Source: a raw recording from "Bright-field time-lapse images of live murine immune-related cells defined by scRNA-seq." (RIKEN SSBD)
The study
Single live mouse cells were filmed in bright field, then isolated by an automated cell picker and profiled by single-cell RNA sequencing, which gave each cell its type. One set covers three cell lines (T cell, leukemia, hematopoietic progenitor); the other covers primary blood CD4+ T, CD8+ T and B cells.

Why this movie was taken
It is one of many recordings pairing a cell's label-free appearance with its sequenced type, and was not chosen for an event. This cell was typed as T cell line; the three lines were probably imaged as a mixture (inferred from the file name). Greyscale transmitted light, Nikon Ti2-E, 20x objective, one focal plane; brightness is optical contrast and depends on focus, not a reporter. 30 frames, 1 min apart, 0 to 29 min. No treatment or control is recorded; medium, temperature and substrate are unknown. The 32 x 32 µm crop appears re-centred on the cell in each frame (inferred), so travel cannot be read. The 100 x 100 px frames were enlarged 4x (0.08 µm per pixel as shown; true sampling 0.32 µm) with fixed contrast; none were dropped or averaged.

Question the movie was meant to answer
What do the outline, size and internal texture of this cell look like over 29 min, and do they change?

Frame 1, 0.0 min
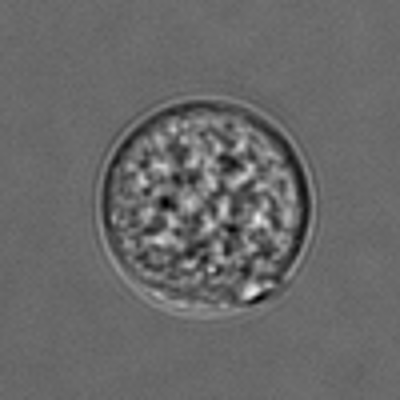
The subject is a single mouse T-lineage cell, identified by its transcriptome after filming. A cultured line like this keeps growing and dividing, so its cells are usually much larger than resting blood T cells, which are typically 6-8 µm across. Beneath the plasma membrane, an actomyosin cortex sets surface tension: even tension rounds a suspended cell, whereas polarised actin assembly and myosin contraction produce a leading edge and a rear uropod. Inside, a large nucleus normally leaves limited room for mitochondria, vesicles and lipid droplets. Without labels, contrast comes from refractive-index differences, and the recording asks whether form and texture hold steady over 29 min.

At the start the cell is rounded and unpolarised, with a nearly circular, smooth outline about 16-17 µm across and no protrusion or uropod, which suggests evenly distributed cortical tension and little or no spreading. Coarse granularity fills the cell and no nuclear boundary can be made out, probably because organelles and chromatin overlap in this one focal plane. One strongly refractile body sits at the margin, perhaps a lipid droplet, a vesicle or a small surface bleb. The large size and roundness could fit a growing, late-cycle cell, but mitotic rounding or osmotic swelling before death would also fit; a single frame cannot establish viability.

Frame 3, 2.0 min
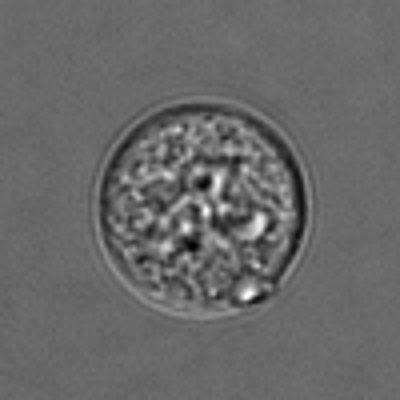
The cell holds its surface steady while its interior rearranges. The outline stays round at about 16-17 µm, so the cortex is neither polarising nor contracting, and no rapid swelling is under way. From 0 to 1 min part of the granular pattern carries over. By 2 min the centre has turned over almost completely, and the evenly coarse texture gives way there to larger, smooth-edged bright and dark structures surrounded by finer grain. The rim hardly changes in that minute, so refocusing of the whole cell is a poor explanation, although organelles or nuclear folds could still move vertically. Vesicles and mitochondria shifted by motors and cytoskeletal stirring could do this in a minute. In Jurkat T cells such particle motion depends partly on ATP and myosin II, but ATP depletion only roughly halves the diffusion coefficient [PMC8222795], so motion alone does not prove health.

The refractile body stays at the same place on the margin, beside a slightly flattened stretch of surface. This argues against the cell simply turning in the image plane, and its persistence makes a quickly cycling bleb less likely than a lipid droplet, vacuole or attached fragment.

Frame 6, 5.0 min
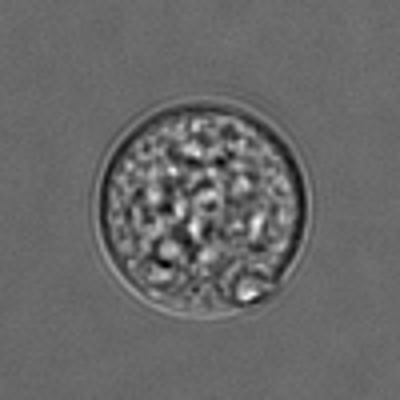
The cell keeps stirring its contents inside a mechanically quiet surface. Its outline remains round and about the same size, with no protrusion, furrow or blebbing, so neither migration nor cytokinesis has begun and gross swelling is not evident. The larger central structures seen at 2 min are partly carried over to 3 min, then give way to other patterns, and new rounded bodies, about 1-2 µm wide, stand out by 5 min. That coarsening was therefore part of ongoing fluctuation, not the start of a lasting change. Vesicles or mitochondria are probably moving through the focal plane; a weaker cell edge at 3 min suggests that focus also shifted briefly.

Not everything moves freely: a bright inclusion between the centre and the edge, on the marginal body's side of the cell, recurs every minute within about 1 µm, and the marginal body keeps its place beside the flattened surface. That body looks longer and narrower only at 3 min, when the rim weakens, so focus rather than deformation probably explains the change. The inclusion may be held by the cytoskeleton or by crowding, whereas the smaller granules are more mobile. Active transport and passive jostling still cannot be separated at one-minute sampling.

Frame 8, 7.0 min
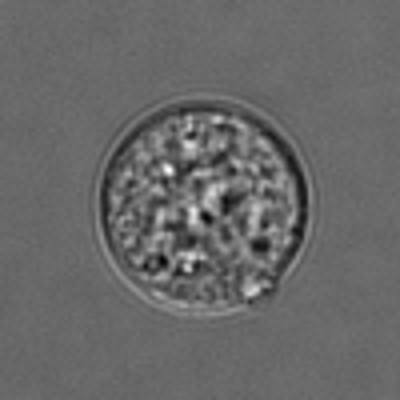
The cell still keeps its contents moving inside a quiet cortex, but some inclusions now look confined rather than freely mixed. The outline stays round and about the same size, with no protrusion, furrow or blebbing. A small bright granule and two elongated inclusions near the cell's middle recur within roughly 1 µm of their places from 5 to 7 min, while much of the pattern around them changes each minute. Crowding, or tethering to cytoskeleton or the nuclear surface, could hold these structures while smaller vesicles jostle past, although identity is uncertain at this sampling.

The marginal body stays beside the flattened surface but looks rounded at 5 min, band-like at 6 min and irregular at 7 min. The band coincides with a weaker cell rim, as it did at 3 min, so a focus shift is the simplest explanation. A deformable vesicle, a cluster or a tilting attached fragment remains possible.

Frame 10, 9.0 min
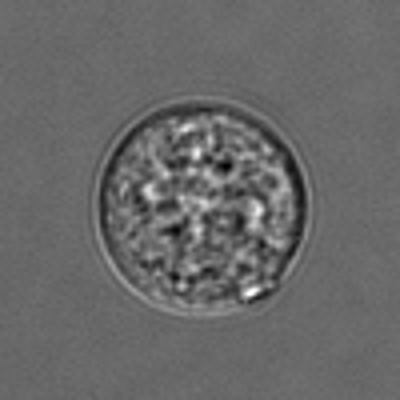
The cell still renews its internal pattern each minute beneath a cortex that neither contracts nor polarises. The outline stays round and about the same size, and the rim looks similarly sharp from 7 to 9 min. A focus shift is therefore a weaker explanation for this turnover, and real organelle movement more likely, although vertical motion would look much the same.

Confinement is selective. An elongated inclusion between the centre and the cell edge stays within about 0.5 µm of its place while brightening and curving, as a tethered or crowded mitochondrion or vesicle cluster might. The small bright granule noted earlier cannot be followed past 7 min, so its hold was brief or it left the focal plane. The coarse dark patches fade at 8 min and form elsewhere by 9 min, which is fluctuation rather than vacuole growth.

The marginal body is compact and elongated along the flattened surface at both 8 and 9 min. That fits a firmly attached structure, but does not identify it.

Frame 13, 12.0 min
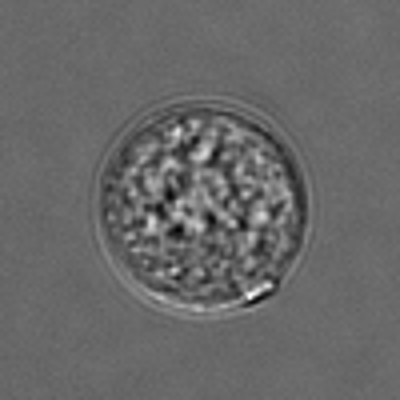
The cell holds several internal structures nearly in place for three minutes while the material around them keeps changing. The elongated inclusion between centre and edge recurs every minute within about 0.7 µm, appearing rounded at 10 and 12 min but longer at 11 min. A bright inclusion in the outer half of the cell and a dark patch near the centre also recur close to their 9 min positions. This strengthens the case for crowding or tethering, perhaps to cytoskeleton or the nuclear surface, although similar structures replacing one another remain possible. By contrast, a prominent dark spot beside a bright crescent appears only at 10 min.

The marginal body shows two refractile parts at 10 and 11 min, then one bar about 2.5 µm long. The dark rim is weaker at all three times than at 9 min, most of all at 12 min, and the body also lengthened when the rim weakened at 3 and 6 min. Its change of form is therefore probably focus rather than deformation, and does not decide between a droplet, a cluster and a fragment. The cortex stays round and unpolarised, with no clear change in size. The finer grain at 12 min may share the same cause.

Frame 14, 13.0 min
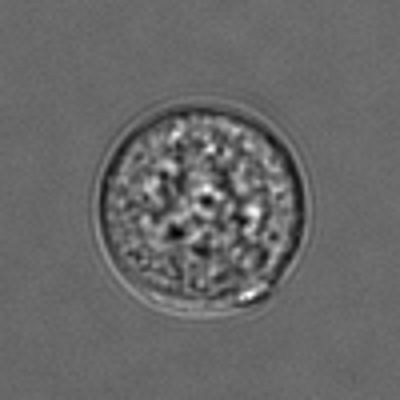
The cell keeps some internal structures in place while others change around them, all inside a quiet, round cortex. Within one minute a dark core about 1 µm wide, ringed by brighter material, appears near the centre. It could be a vesicle, vacuole or droplet entering the focal plane, or a nearby dark spot from 12 min that shifted by just over 1 µm; a single appearance does not show that a new organelle formed.

The rim is now darker and more even, and coarse texture has returned, supporting a focus change as part of the difference from 12 min. Even so, the dark patch near the centre, a bright granule near the cell edge and the bright inclusion in the outer half with its dark neighbour recur within about 0.7 µm. Persistence across that change favours crowding or tethering over chance resemblance.

The marginal body stays beside the flattened surface but is less sharply bar-like, so its earlier straight shape may partly reflect focus or tilt.

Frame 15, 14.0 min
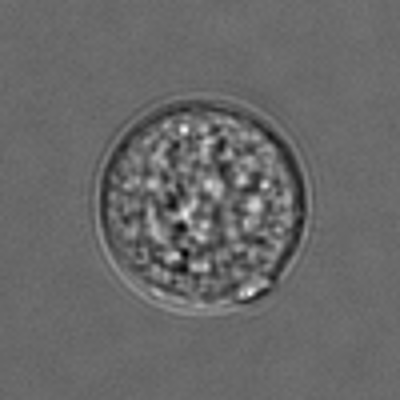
The cell loses the ringed dark core within a minute, so that structure was a transient arrangement in the focal plane rather than a stable new vacuole. A vesicle or droplet probably moved out of focus or shifted. A bright patch now lies just over 1 µm away, but one-minute sampling cannot show whether it is the same object. The rim stays dark along most of the edge, so a large focus change is not evident, though a small one could reverse an inclusion's contrast.

Selective confinement continues. The dark patch near the centre, the bright granule near the cell edge and the bright inclusion in the outer half recur within about 0.7 µm, although the inclusion is rounder and has lost its dark neighbour. Other dark spots and a curved bright band appear between them, showing how local the turnover is.

The cortex remains round and unpolarised, with the marginal body still attached beside the flattened surface.

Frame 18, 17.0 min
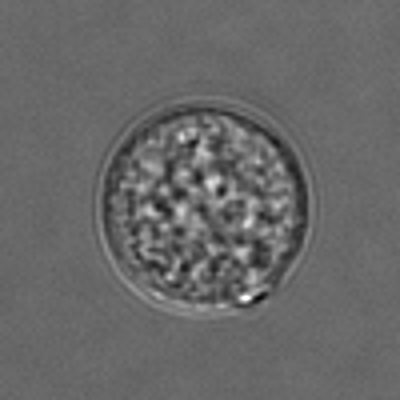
The cell keeps reorganising its contents around a few partly confined structures, while its cortex stays mechanically quiet. The dark patch near the centre and its bright neighbour recur every minute, each within about 1 µm, but the patch is broad and very dark at 15 min, elongated at 16 min and small again by 17 min. This looks like a tethered or crowded organelle cluster changing depth or orientation, not vacuole growth. The bright inclusion in the outer half and a bright granule near the edge opposite the marginal body also stay within about 1 µm. The curved band broadens and fades, and a rounded, dark-bordered body appears near the centre only at 16 min.

The marginal body goes from a broad bar at 14-16 min to a compact bright spot beside a dark one at 17 min, without leaving the flattened surface. Tilt or deformation could do this, though the finer grain and softer rim at 17 min make some refocusing likely. The cell remains round and about 16-17 µm across, with no sign of polarising or dividing.

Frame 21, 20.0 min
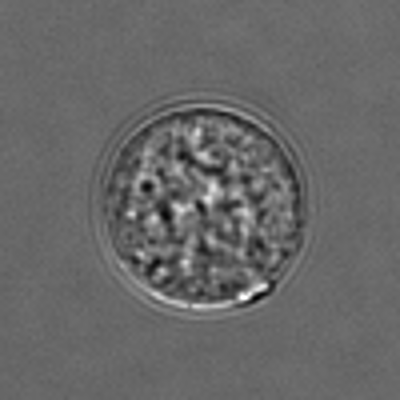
The cell keeps most of its contents in flux but holds a few bodies long enough to follow, and its cortex neither polarises nor contracts. A ringed dark core about 1 µm wide stands out near the cell edge at 19 min and again at 20 min, shifted by only about 0.5 µm and rounder. Unlike the core at 13 min it outlasts one frame, as a vesicle or droplet held by crowding or cytoskeleton might. A fuzzy dark spot lay there at 18 min, so it may have entered the focal plane rather than formed. A dark patch about halfway to the centre recurs each minute within roughly 1 µm, whereas a curved band elsewhere appears only at 20 min.

The marginal body returns to a two-part bar at 18 min, broadens at 19 min and is a bar about 2.5 µm long by 20 min. Its compact shape at 17 min was therefore temporary, fitting tilt, deformation or focus. The slightly narrower dark outline at 20 min comes with extra bright fringes, so refocusing explains it better than shrinkage.

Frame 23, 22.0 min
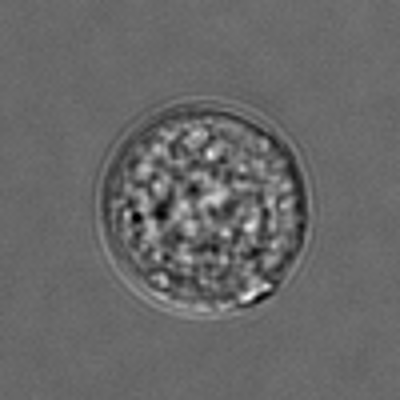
The cell keeps a few organelle-sized bodies near their places for minutes while the contents between them turn over. The ringed core near the cell edge is still there at 21 min, within about 0.3 µm of its 20 min place but more oval and less dark, so it lasted at least three frames. By 22 min a bright spot occupies roughly that site, while a compact dark spot appears about 2.5 µm away. The core may have travelled there, or it may have changed depth while another vesicle or droplet came into focus.

The neighbouring dark patch stays within about 0.5 µm throughout, which favours tethering or crowding, and a bright granule in the opposite half recurs at 21 and 22 min. The curved band seen at 20 min is gone within a minute.

The dark outline widens again as the extra fringes fade, supporting refocusing over shrinkage at 20 min. The cortex stays round and unpolarised, and the marginal bar remains attached.

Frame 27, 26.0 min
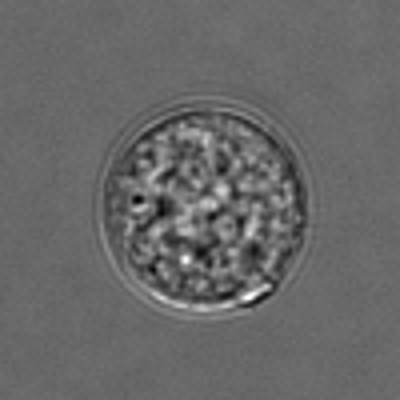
The cell carries one vesicle- or droplet-like body about a micrometre wide through all five frames, the clearest evidence yet that its contents are mobile but constrained. The compact dark spot seen at 22 min moves about 0.8 µm, then 1.4 µm inward and along the edge, before drifting partly back by 26 min. The marginal bar barely moves, so whole-cell rotation in the image plane does not explain this path. Loose tethering or crowding with cytoskeletal jostling fits better than one sustained motor run, though brief runs between frames remain possible. A bright border at 24 min links the spot in appearance to the earlier ringed core, without proving identity.

The neighbouring dark patch stays within about 1 µm as it changes shape, and an elongated bright inclusion on the opposite side also recurs. A curved dark band beside that inclusion is distinct only at 25 min.

The cortex remains round, with no blebbing or furrow; the strengthening bright rim along one side suggests refocusing or slight tilt, not remodelling.

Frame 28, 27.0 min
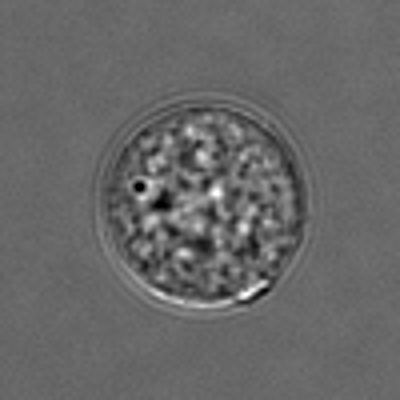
The cell keeps its vesicle- or droplet-like body in view for a sixth consecutive frame, and the body now shows a round dark core about 1 µm wide inside a nearly complete bright ring. At 26 min the bright border lay mainly on one side, so the body has probably come to a different depth or focus rather than grown. The symmetrical ring fits a near-spherical droplet or vesicle and strengthens its resemblance to the ringed core of 19-21 min, though identity remains unproven. It moves about 0.7 µm along the edge, away from the marginal bar, once the small shared shift of the cell is allowed for, a step no larger than its earlier wandering.

The neighbouring dark patch stays within about 0.5 µm but becomes darker and triangular, and the elongated bright inclusion looks rounder near the same place. Loose confinement therefore still fits. The cortex remains round, with no furrow, blebbing or polarity, and the bar stays attached.

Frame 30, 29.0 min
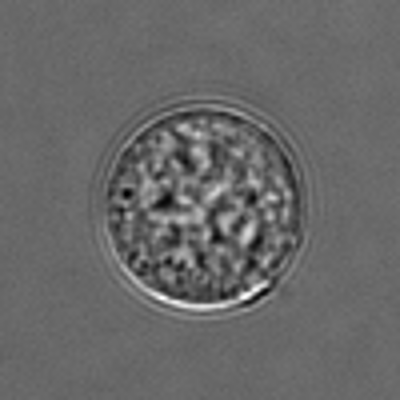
The cell's vesicle- or droplet-like body drifts outward, ending about 1 µm nearer the membrane, most of that in the first minute, while the dark patch beside it stays within about 0.4 µm. Their separation grows from about 2 to 3 µm, so they are not rigidly linked. The net shift still fits loose confinement or a brief motor-driven run. The body has lasted eight frames, but its core is fainter by 29 min and its bright ring nearly gone, probably because its depth or focus changed.

The inclusion on the opposite side lengthens again within about 0.7 µm of its place, and small dark granules gather near the edge only at 29 min. A brighter, more complete rim draws the dark outline in, but the outermost fringe has not moved inward, so refocusing fits better than shrinkage.

Over 29 min the cortex stays round, never polarising, blebbing or furrowing; the dark outline has narrowed gradually from about 16 to 15 µm as the rim brightened. The texture fluctuates without a lasting trend around a few sites that persist: a bright inclusion midway to the edge on the marginal body's side can be found at nearly the same place in every frame, and the dark patch recurs near its place throughout. Much of the internal layout is therefore held, not freely mixed. Viability and cell-cycle stage remain unresolved.

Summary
This T-lineage cell keeps a mechanically quiet surface around a restless but partly anchored interior. An actomyosin cortex normally sets shape. Here the outline stays round and unpolarised from 0 to 29 min, which fits even cortical tension, although passive swelling could also round a cell. Organelles, probably vesicles, mitochondria and droplets, shift enough that much of the internal pattern changes each minute. This turnover is no greater in minutes when the rim shows a focus change, so movement, including vertical movement, probably contributes most of it.

Some structures are held for the whole recording. A bright inclusion midway to the edge is found within about 1 µm of its place in every frame, and a dark patch on the other side of the centre recurs near its place throughout, as crowding or tethering would produce. A ringed core lasts from 19 to 21 min. A vesicle- or droplet-like body about 1 µm wide is followed from 22 to 29 min, moving about 0.4-1.5 µm per minute along and toward the edge while the dark patch moves less. A refractile body stays beside a flattened stretch of margin throughout. The cell shows no polarisation, division or blebbing; travel cannot be read from a re-centred crop. Motor transport and passive jostling cannot be separated at this sampling: in Jurkat T cells particle motion depends partly on ATP and myosin II, yet ATP depletion only about halves the diffusion coefficient [PMC8222795].

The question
The movie answers the question partly. The outline is clear: round, smooth apart from one flattened stretch with its marginal body, and lasting from 0 to 29 min. The dark outline narrows gradually, with reversals, from about 16 µm to about 15 µm, briefly overshooting that course at 20 min and staying narrow from 24 min. The rim brightens in step, and the outermost fringe stays near 18.3-18.5 µm across, so a slow change of focus or height explains this better than shrinkage. Texture is coarse and granular; its pattern changes minute by minute, but its grain size and contrast have no lasting trend and several sites persist. Viability, cell-cycle stage and volume cannot be read from one focal plane.

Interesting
1. The marginal body keeps its place on the flattened surface for 29 min. It is compact in most early frames and a bar nearly 3 µm long at the end, but its apparent length follows the rim's focus changes, so much of its varying shape is probably optical. It could be an attached fragment, a small adhesion or a cortex-held vesicle cluster. Confidence is high for persistence, low for identity. Membrane, actin and lipid dyes with z-stacks would separate these.

2. The body followed from 22 to 29 min moves relative to both the marginal body and the dark patch, while other sites hold for the whole recording, suggesting loose confinement within a fixed layout. Confidence is moderate. Sub-second tracking with lysosome and lipid dyes, before and after nocodazole or ATP depletion, would distinguish motor transport from passive motion.

3. The cell is unusually still, large and weakly outlined. Three other cells of the same T cell line in this dataset change outline from minute to minute, are smaller and have a strong bright edge, and so do one progenitor and one leukemia cell. A dilute, swollen or dying cell would fit the low edge contrast and lost shape activity. Mitotic rounding, which combines cortical tension with osmotic swelling [PMC7423972], would also fit the round form, though no chromosome plate or nuclear boundary is visible. A different height in the dish could weaken the edge but not stop shape change. Confidence is high for the difference, low for any cause. A viability dye, a live DNA dye and longer filming would test these, and the cell's own transcriptome could be checked for G2/M genes and mitochondrial read fraction.

